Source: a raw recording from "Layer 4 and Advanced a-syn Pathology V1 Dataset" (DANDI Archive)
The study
The authors injected alpha-synuclein preformed fibrils, which seed Lewy-like aggregates, into mouse primary visual cortex (V1) and imaged neuronal calcium in vivo, in layer 4 at 3-6 months and, in Thy1-jRGECO1a mice, at an advanced stage (11-13 months).

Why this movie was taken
It is one of many runs in the advanced-stage set: live Thy1-jRGECO1a mouse 1166, V1, 12 months after injection. The file does not say whether this mouse got fibrils or was a control. Two-photon imaging of jRGECO1a, a red calcium indicator in excitatory neurons that brightens when they fire; it does not label aggregates. The run is labelled DG, read as drifting gratings; stimulus times are not stored. Left: fluorescence, fixed contrast. Right: same field, rise above each pixel's 30th percentile, 0% (black) to +32% (white); fine speckle is noise, embossed edges are tissue motion. Excerpt of 59.6 s (raw frames 649-1248 of 1500, 10 Hz), 4 averaged per frame, so 0.4 s per frame; rigidly aligned, smoothed in time and space, so brief events are blurred. Spatial scale not recorded; the view may be rotated or mirrored. Not chosen for its content; it may be uneventful.

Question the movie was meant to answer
What calcium activity, if any, occurs in this V1 field during a visual stimulation run, where and when?

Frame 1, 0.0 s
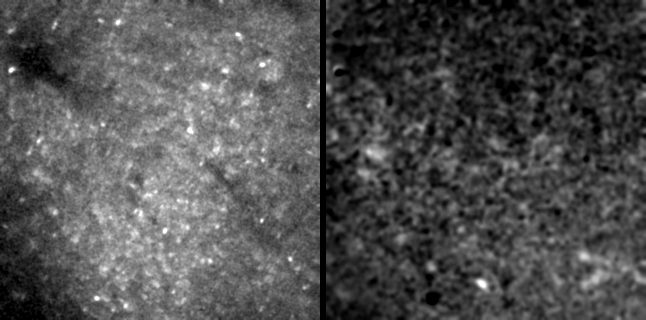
The tissue is primary visual cortex of a living mouse, where excitatory neurons carry jRGECO1a in their cytoplasm. When such a cell spikes, voltage-gated channels let calcium in, the indicator binds it and brightens within tens of milliseconds, then fades as calcium is cleared; in Thy1-jRGECO1a lines the signal halves in about 110-180 ms [PMC6181368]. In healthy V1, drifting gratings drive scattered subsets of cells tuned to each orientation and direction, and the surrounding neuropil responds too [PMC5519560]. The run asks whether this field, 12 months after injection, still shows such activity; whether this mouse received fibrils is unknown, and no aggregates are labelled.

Most of the fluorescence comes from a dense mesh of dendrites and axons (neuropil), with few distinct cell bodies; one rounded outline in the upper right may be a soma. The small, intense puncta could be dendrites cut in cross-section or indicator held in lysosomes, which is known for jRGECO1a [PMC6181368], so their brightness alone does not mean firing. The dark oblique bands are probably shadows of blood vessels absorbing light.

The network is not at rest as the excerpt opens. The neuropil is already raised, by about 5-7% over most of the field and nearly 10% in the lower right. Calcium stands higher still in one compact spot near the lower edge, a looser group of processes in the lower right, and a faint patch on the left, which suggests sparse local activity on top of a diffuse one.

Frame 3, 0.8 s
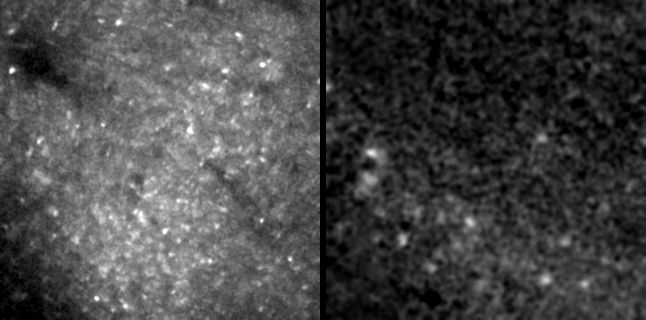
Activity is passing between small groups of processes rather than recruiting the whole population. Calcium in the compact spot near the lower edge falls by 0.4 s and is almost gone by 0.8 s, and the looser lower-right group fades along with it. That pace fits a brief burst of spikes followed by pumping and buffering of calcium, blurred here by the smoothing.

The left patch does the opposite: it strengthens into two neighbouring spots and stays raised, so its neurites or cells are probably still firing. The two spots rise nearly together, which could mean parts of one neuron or two co-active neighbours; the frames cannot separate these.

By 0.8 s, several new small spots have appeared in the lower half, within a slightly raised haze of neuropil, while the upper field stays quiet. One of them, at the lower left, has a dark edge beside it, so slight tissue movement may contribute there. Without stimulus times, visual drive and spontaneous firing remain equally possible.

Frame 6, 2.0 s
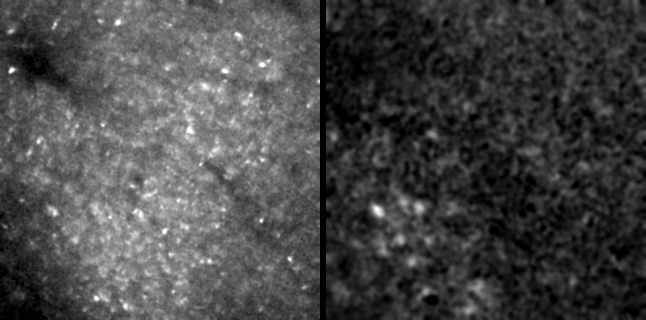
Activity has shifted to a different set of neurites or small cells, now concentrated in the lower left. The paired left spots weaken at 1.2 s and are almost gone by 1.6 s, so their firing had probably stopped or slowed and calcium was being cleared. As they fade, a neighbour just below them rises steadily from 1.2 s and is strongest at 2.0 s, when several more spots join it. The raw fluorescence shows the same handover, which supports a real calcium change. This could reflect differently tuned neighbours or spontaneous firing; the sequence does not show that one excites the next.

The lower-left spot with the dark edge peaks at 1.2 s and then declines, which favours a calcium transient, although movement may still contribute. The lower-right spots are gone by 1.6 s, while a looser patch strengthens near the lower edge.

The neuropil signal also drops at 1.2-1.6 s and is only partly restored at 2.0 s, about 5% above its low point. The steady puncta scattered through the tissue do not brighten in proportion during the recovery, as they would if blood absorbed less light or the laser signal rose, so falling and returning neuropil calcium is the better reading.

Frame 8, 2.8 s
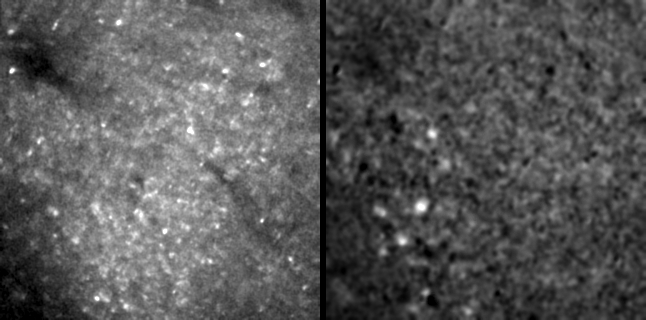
The active set keeps turning over within the lower-left cluster, each neurite or small cell on its own time course. The spot that led at 2.0 s is already weaker at 2.4 s and dim by 2.8 s, as expected if its firing slowed and calcium was being pumped out. Its neighbour toward the midline of the field rises sharply by 2.4 s and stays high, while another just below the pair brightens mainly by 2.8 s. Matching changes in raw fluorescence support real transients. A separate spot farther up also rises by 2.4 s and holds, so the activity is not confined to one cluster. Sustained signal probably means repeated spiking, although indicator decay and smoothing prolong it. The loose patch near the lower edge largely fades.

The neuropil now swells across the upper and right field, but much less along the lower-left margin. It stands about 9% above its low point at 1.6 s, while the steady bright puncta keep almost the same excess over their surroundings. A change of focus or of light absorption should alter those puncta too, so this is probably diffuse dendritic and axonal activity.

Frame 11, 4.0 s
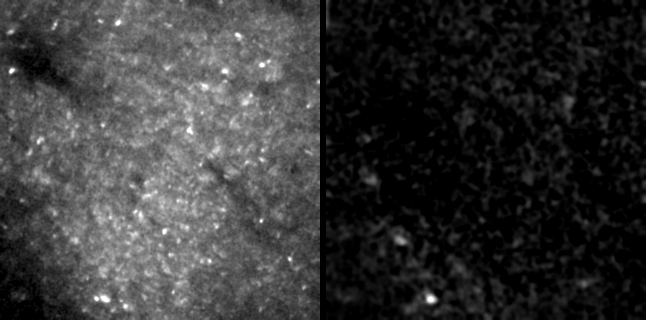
The lower-left cluster is winding down, and activity passes to a structure near the lower edge. The neurite or small cell that led at 2.8 s is weaker by 3.2 s and gone by 3.6 s, and its left neighbour has already faded by 3.2 s, consistent with calcium clearance once firing slows. The one below them peaks at 3.2 s, then declines more gradually, perhaps because spiking tapers off.

A separate spot in the upper right appears at 3.2 s, holds through 3.6 s and is fading by 4.0 s, so the upper field is not silent. The lower-edge structure emerges at 3.6 s and strengthens at 4.0 s, brightening by about a quarter in the raw fluorescence. It is an elongated process beside a small, steady punctum, and that punctum hardly changes, so a local calcium rise is more likely than a shift of the plane.

Meanwhile the neuropil falls by about 8% across almost the whole field and the steady puncta keep their contrast. That fits a diffuse burst of neuropil activity ending, and it does not produce the local changes, which run both up and down.

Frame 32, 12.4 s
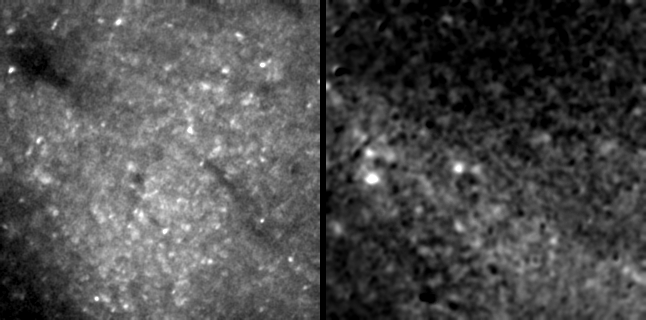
The neuropil is now waxing and waning in a regular rhythm. It peaks at 7.2 s and again at 11.2 s, following the peak at 2.8-3.2 s, so the bursts come about 4 s apart, each lifting most of the field by roughly 9-14% and then collapsing. The steady puncta keep their contrast through both rises, so calcium in many dendrites and axons is a better cause than focus. A regular interval in a grating run suggests drive by repeated stimuli, but stimulus times are missing.

Local sites follow their own schedule. At 4.4-5.6 s several neurites or small cells in the lower left and centre light up together, including the lower of the left-hand pair. The lower-edge structure fires again at 6.4-6.8 s. The lower pair site is raised once more at 8.8-9.6 s, dims, then returns strongly at 12.4 s beside its upper partner. This recurrence at one place suggests cells that fire repeatedly. A more central spot is faint at 11.2 s and clear by 12.4 s, while others bright at 11.2 s are gone by 12.0 s, consistent with brief transients.

The tissue does move at 12.0-12.4 s: edges become embossed and the puncta lose about a tenth of their contrast. The spots at 12.4 s are therefore partly affected, though the pair is too bright and compact for movement alone.

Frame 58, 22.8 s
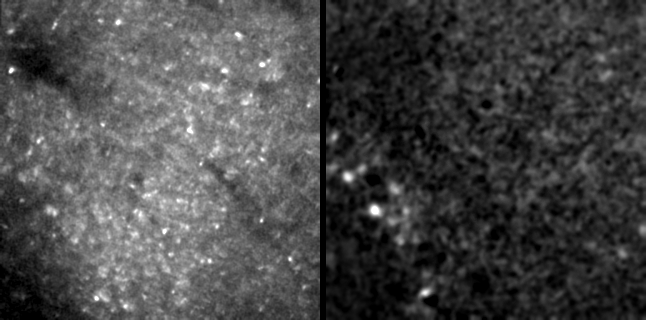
Firing moves from the left-hand pair to the lower edge and then to a lower-left group. The pair reaches its strongest rise at 12.8-13.6 s, more than 50% in raw fluorescence. The upper site then clears, while the lower one rebounds at 15.2-16.0 s, so the two are not strictly coupled. The lower-edge structure is raised almost continuously from 15.2 to 18.0 s, dims at 18.4-18.8 s, and is bright again at 19.6-21.2 s. Its neighbouring punctum stays steady, which supports prolonged, repeated firing.

The neuropil peaks again at 15.2 s and, more weakly, near 19.6 s, keeping the 4 s interval. A regular external drive, most simply one grating presentation per cycle, is now the likeliest explanation.

At 20.8-21.2 s several sites across the middle of the field brighten almost together within an oblique band of neuropil. The more central ones fade by 21.6-22.4 s, while the lower-left group stays raised. Its leader dims by 22.4-22.8 s as a neighbour strengthens. Both are visible at 22.4 s, and the neighbour also brightens in raw fluorescence, so this is probably a new calcium rise rather than displacement. A looser patch beside the leader outlasts the band, as expected from local dendrites or axons. Shared drive, visual or spontaneous, could explain the near-synchronous onset.

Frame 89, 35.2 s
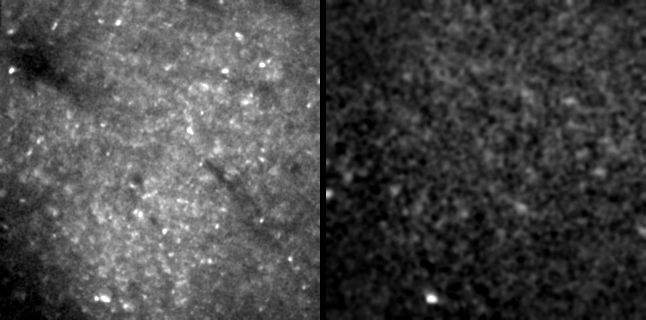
The neuropil keeps its 4 s rhythm, peaking near 23.2, 27.2, 31.2 and 35.2 s, while local neurites or small cells fire on less regular schedules. Each swing is about 7-10%, and the steady puncta barely change, so stimulus-driven neuropil calcium fits better than repeated focal shifts.

The lower-left group is active again at 24.4-25.2 s. The lower-edge structure is raised from about 27 to 31 s with brief dips, silent at 31.6-32.4 s, and active again from 33.2 s, so its strong signal at 35.2 s is the continuation of a bout rather than a new onset. The small punctum beside it stays steady.

By 31.2 s left-hand sites and one more central are bright, while the 22.8 s leader between them is silent. An oblique row extends from them by 31.6 s, perhaps one process crossing the plane or co-active neighbours. The row is still visible at 32.0 s after the neuropil has fallen and has faded by 32.8 s, which favours calcium transients that clear more slowly than the surrounding signal. A different central site, also bright at 30.4 s, rises to a peak at 33.6 s and is nearly gone by 34.4 s. It coincides with a bright punctum, so motion could contribute, although nearby puncta do not change with it.

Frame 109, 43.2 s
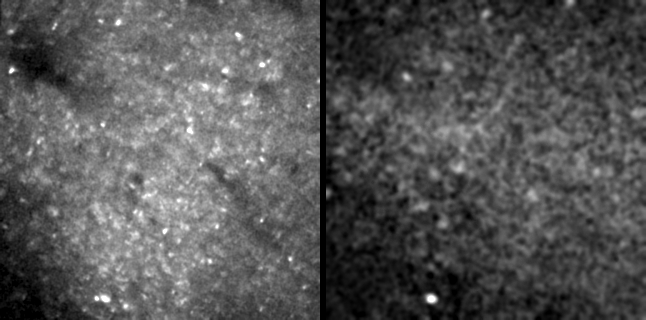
Local firing at the lower edge and lower left continues between two neuropil peaks, at 39.2 and 43.2 s, which keep the 4 s rhythm. The peak at 39.2 s is weak and the one at 43.2 s strong, so the size of the diffuse response varies from cycle to cycle. Different gratings or arousal could cause that.

The lower-edge structure stays bright to about 38 s and fades by 40 s, then jumps again by 42.4 s, before most of the neuropil, and stays high. The punctum beside it remains nearly steady, so repeated calcium rises are likelier than movement. One lower-left site, the 22.8 s leader, is active alone at 37.2-38.0 s while the neuropil is low. A spot right of centre is bright at 39.2-39.6 s and nearly gone by 40.0 s, consistent with a short transient. Several lower-left sites then brighten together at 40.8 s, persist at 41.2 s and are almost gone by 41.6 s, so shared local firing is plausible.

The diffuse signal at 40.8-41.2 s survives only toward the lower left, whereas at 43.2 s it fills the upper and middle field and leaves that corner dark. Tissue there probably responds at a different time or to different stimuli. The fine pattern and the puncta hold, so tilt is not needed to explain the reversal. A thin oblique line, faint at 42.8 s and clearer at 43.2 s, could be an active dendrite.

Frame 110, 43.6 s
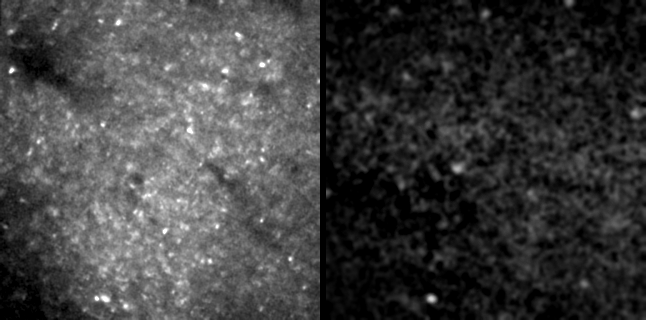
The neuropil burst ends, and calcium is cleared across nearly the whole field within 0.4 s, leaving a weak remnant in the middle and right. So rapid a fall is within reach of this indicator, whose signal halves in 110-180 ms in Thy1-jRGECO1a mice [PMC6181368]. The steady puncta hold or slightly gain contrast while the surrounding mesh loses about 6%, which fits neuropil falling silent better than a focal shift.

The oblique line is lost with the neuropil, so whether it was one active dendrite or part of the wider response cannot be decided.

A site left of centre stays nearly as bright while its surroundings darken, so its calcium is probably still raised, either from continued spiking or slow clearance. It borders a small dark gap in the raw fluorescence, so slight displacement may add to it. A right-edge spot also persists, whereas the upper-left spot and one right of centre fade. The lower-edge structure dims but outlasts the neuropil, and the punctum beside it changes little, so its firing is probably winding down on its own course.

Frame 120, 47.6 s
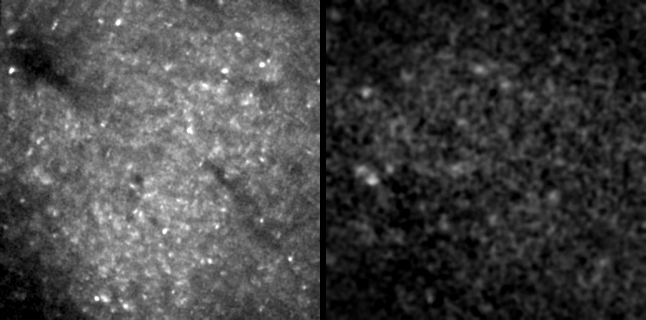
The cortex falls quiet, then a group of left-hand neurites or small cells becomes active in sequence. At 44.4 s nearly all the tissue is about 5% below its baseline, and the site that outlasted the burst at 43.6 s is gone too. This is the low phase of the neuropil rhythm, deepened by a slow loss of signal over the recording; the steady puncta keep their contrast, so a focal shift or blood absorption is an unlikely cause.

A lower-left site stands out by 44.8 s, peaks near 45.6 s and is almost gone by 46.8 s. By 46.4 s several neighbours up and around it have risen. Most then weaken, while the lower member of the recurrent left-hand pair strengthens and its upper partner joins by 47.6 s. These staggered courses, with a matching raw-fluorescence patch at the pair, fit local bursts followed by calcium clearance. The local onset precedes the neuropil, which peaks again at 47.2 s, exactly one cycle after the last peak. Shared visual drive is possible, but stimulus times are missing.

The lower-edge structure fires again at 45.2-46.8 s and fades to baseline by 47.6 s, as the neuropil rises. Its neighbouring punctum changes far less, so this is a separate calcium transient.

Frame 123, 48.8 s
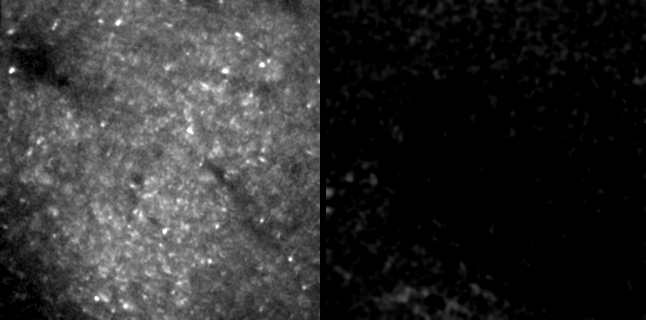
The left-hand pair's burst is ending as the neuropil drops into the low phase of its 4 s cycle. The pair is weaker at 48.0 s, though it still stands out after the surrounding signal has collapsed, as expected if calcium remained raised there. By 48.4 s it is nearly lost, and only a weak trace shows at 48.8 s. Slowed firing with calcium clearance explains this, although the falling background exaggerates it.

The neuropil loses about 10% between 47.6 and 48.4 s, while the steady puncta keep their contrast and the tissue does not visibly shift. A widespread end of dendritic and axonal activity is therefore better supported than a focal shift.

The centre and right are now below baseline, whereas tissue along the lower-left margin and lower edge stays at or slightly above it. That region seems to follow the rhythm less closely, perhaps because its neurites respond to another part of the visual field or to other stimuli; its dimness makes this uncertain. The lower-edge structure is inactive here and dim beside its unchanged punctum.

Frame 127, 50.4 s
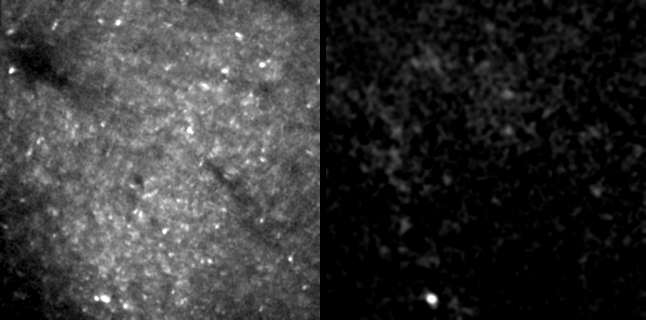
The small structure near the lower edge undergoes another strong calcium rise, after its earlier bouts. It is inconspicuous at 49.2 s, faint in raw fluorescence by 49.6 s, clear at 50.0 s and far brighter at 50.4 s, gaining about 30%. The neighbouring punctum stays in place and changes much less while this one brightens beside it, so sideways or axial movement is a poor explanation. The surrounding neuropil patch has been fading since 49.2 s, so the diffuse signal is not carrying the rise either. A bouton, dendrite segment or small cell firing repeatedly would fit the climb over about 0.8 s.

The upper and left-hand neuropil recovers gradually while the puncta hold their contrast, consistent with the next diffuse response beginning; much of the lower field stays low. One spot above centre appears at 49.6 s, before most of that recovery, and persists, so it may be firing. Another below it emerges at 50.4 s but lies beside a bright punctum, so it is less secure. The left-hand pair's trace is lost.

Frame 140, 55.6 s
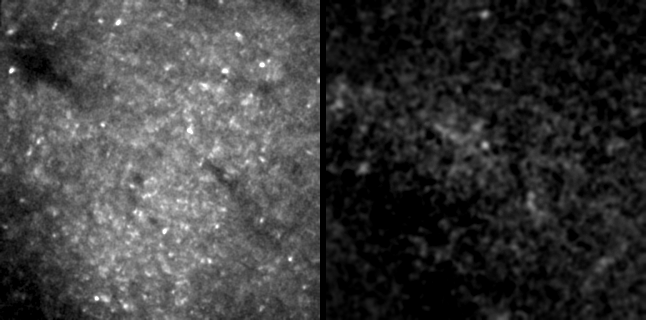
The lower-edge structure ends its calcium rise gradually, and the neuropil goes through one weak and one strong response. The structure is still bright at 51.2 s, much dimmer by 52.0 s and back near baseline by 53.2 s, while the neighbouring punctum remains. A second small site just to its left is active at 51.2-52.4 s, outlasting the fall of the neuropil. Both courses fit firing that stops and calcium that clears locally. When the neuropil rises again at 54.8 s the structure does not return, so it is not simply following the diffuse signal.

The neuropil peaks weakly at 51.2 s and strongly at 55.2 s, again 4 s apart. At 52.0 s almost everything except the lower-left margin is below baseline, the low phase already seen at 48.8 s. The puncta keep their contrast during this fall, which argues against a repeated tilt.

At 53.6-54.0 s an oblique band of left-hand neuropil and several small sites within it brighten briefly, indistinct by 54.8 s, consistent with local firing between the main peaks. By 55.6 s a short oblique streak and an adjacent spot stand out near the centre, perhaps an active neurite. A band at 54.8 s follows the edge of a vessel shadow, where tissue movement may contribute. The lower left stays dark, as at several earlier neuropil peaks.

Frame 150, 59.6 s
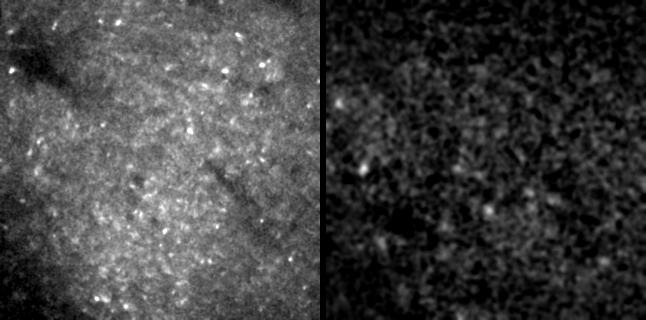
The neuropil rhythm continues to the end of the excerpt, and a few neurites or small cells fire through its low phase. By 56.4 s nearly all the tissue is below baseline except the lower-left margin, the same low phase as at 48.8 and 52.0 s. The puncta keep their contrast again, so a pause between diffuse responses fits better than repeated tilt. The signal recovers through an oblique band at 58.4 s and is widespread by 59.2-59.6 s, one cycle after the 55.2 s peak. The streak seen at 55.6 s is lost with the neuropil, which leaves its identity open.

Two small lower-left spots hold through 56.8 s and are gone by 57.6 s. The lower-edge structure rises weakly at 56.8-57.6 s, while the neuropil is low, and again near 58.8 s. A site farther up is faint from 56.8 s, before the neuropil returns, brightens with neighbours at 58.4 s and is gone by 59.6 s despite the recovered neuropil. That course favours a calcium transient.

By 59.6 s another left-hand site is strong, with a matching raw-fluorescence patch, so it is probably a new burst. A fresh central spot is less secure. The 4 s regularity points to visual drive of the neuropil, but without stimulus times no local site can be assigned to a grating.

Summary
Excitatory V1 neurons carry jRGECO1a, which brightens when spikes let calcium in and fades as calcium is cleared. Two kinds of activity are superimposed here. The first is a rhythm of the neuropil across nearly the whole field: it peaks near 3, 7, 11, 15, 19.5, 23, 27, 31, 35, 39, 43, 47, 51 and 55 s and is rising again at 59 s, a 4.0 s period held for 15 cycles, with an average swing of about 8%. It is weakest and most irregular along the dim lower-left margin. The second is sparse firing of small neurites or cells whose active set keeps changing. The left-hand pair is raised at 0-0.8 s and is strongest at 12.8-13.6 s; its lower site also rises near 5, 9, 15.5 and 19.5 s. A lower-left cluster leads at 2-4 s and again at 21-25 s, left-hand sites fire at 31-32 s, and a left-hand sequence runs at 45-48 s. A lower-edge structure fires in about ten bouts: near 4 and 6.5 s, 15-18, 19-21, 27-31, 33-38, 42-43.5, 45-47 and 50-51.5 s, and weakly at 57 s. The field-wide collapses at 44.4, 48.8, 52.0 and 56.4 s are low phases of the rhythm, deepened by a slow signal loss of about 6% over the minute.

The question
Largely answered. Local calcium activity occurs throughout: sparse transients, mostly on the left, lower left and lower edge. A widespread neuropil response also occurs, and it is probably visually driven. Its 4.0 s period accounts for about 60% of the faster variation of the whole-field signal here and 27-48% in four other grating runs, but only about 5% in a spontaneous run of the same mouse one month earlier. It is unlikely to be focus, blood absorption or laser drift, because steady puncta keep their contrast (0.5 ± 0.5% change) while the neuropil around them swings 7.6%. It is unlikely to be screen light, because the rise scales with local neuropil brightness. Tissue did shift at 12.0-13.2 s. In other V1 recordings, grating responses of the neuropil are strong, coherent across the field and more reliable than those of neighbouring cells [PMC5519560]. Individual sites are not clearly locked to the cycle, so their visual or spontaneous origin stays open without stimulus times. Without treatment identity, nothing here can be attributed to alpha-synuclein pathology.

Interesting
1. The 4 s rhythm suggests that this cortex still receives regular visual drive 12 months after injection, even though few cells stand out. Response size varies between cycles, weak at 39.2 s and strong at 43.2 s, which could reflect orientation or arousal. Fairly sure of the rhythm and that it is neuropil calcium; moderately sure that gratings cause it. Test with the stimulus log, a blank-screen run, and running and pupil records.

2. The left-hand neighbours are only partly coupled. Both brighten near 0.8, 13 and 46-47 s, but the lower one also brightens without an equal upper event near 5, 9, 15.5 and 19.5 s. They could be separate cells with shared input, or compartments of one neuron. Moderately sure; test with a volumetric stack, sparse labelling and correlation over the full run.

3. The lower-edge structure repeatedly gains about 30% beside a small punctum that changes by only a few percent, and its bouts do not follow the neuropil rhythm. A repeatedly active bouton, dendrite or small cell is likelier than tilt. Fairly sure; test with fast multi-plane imaging and a calcium-insensitive reference fluorophore.

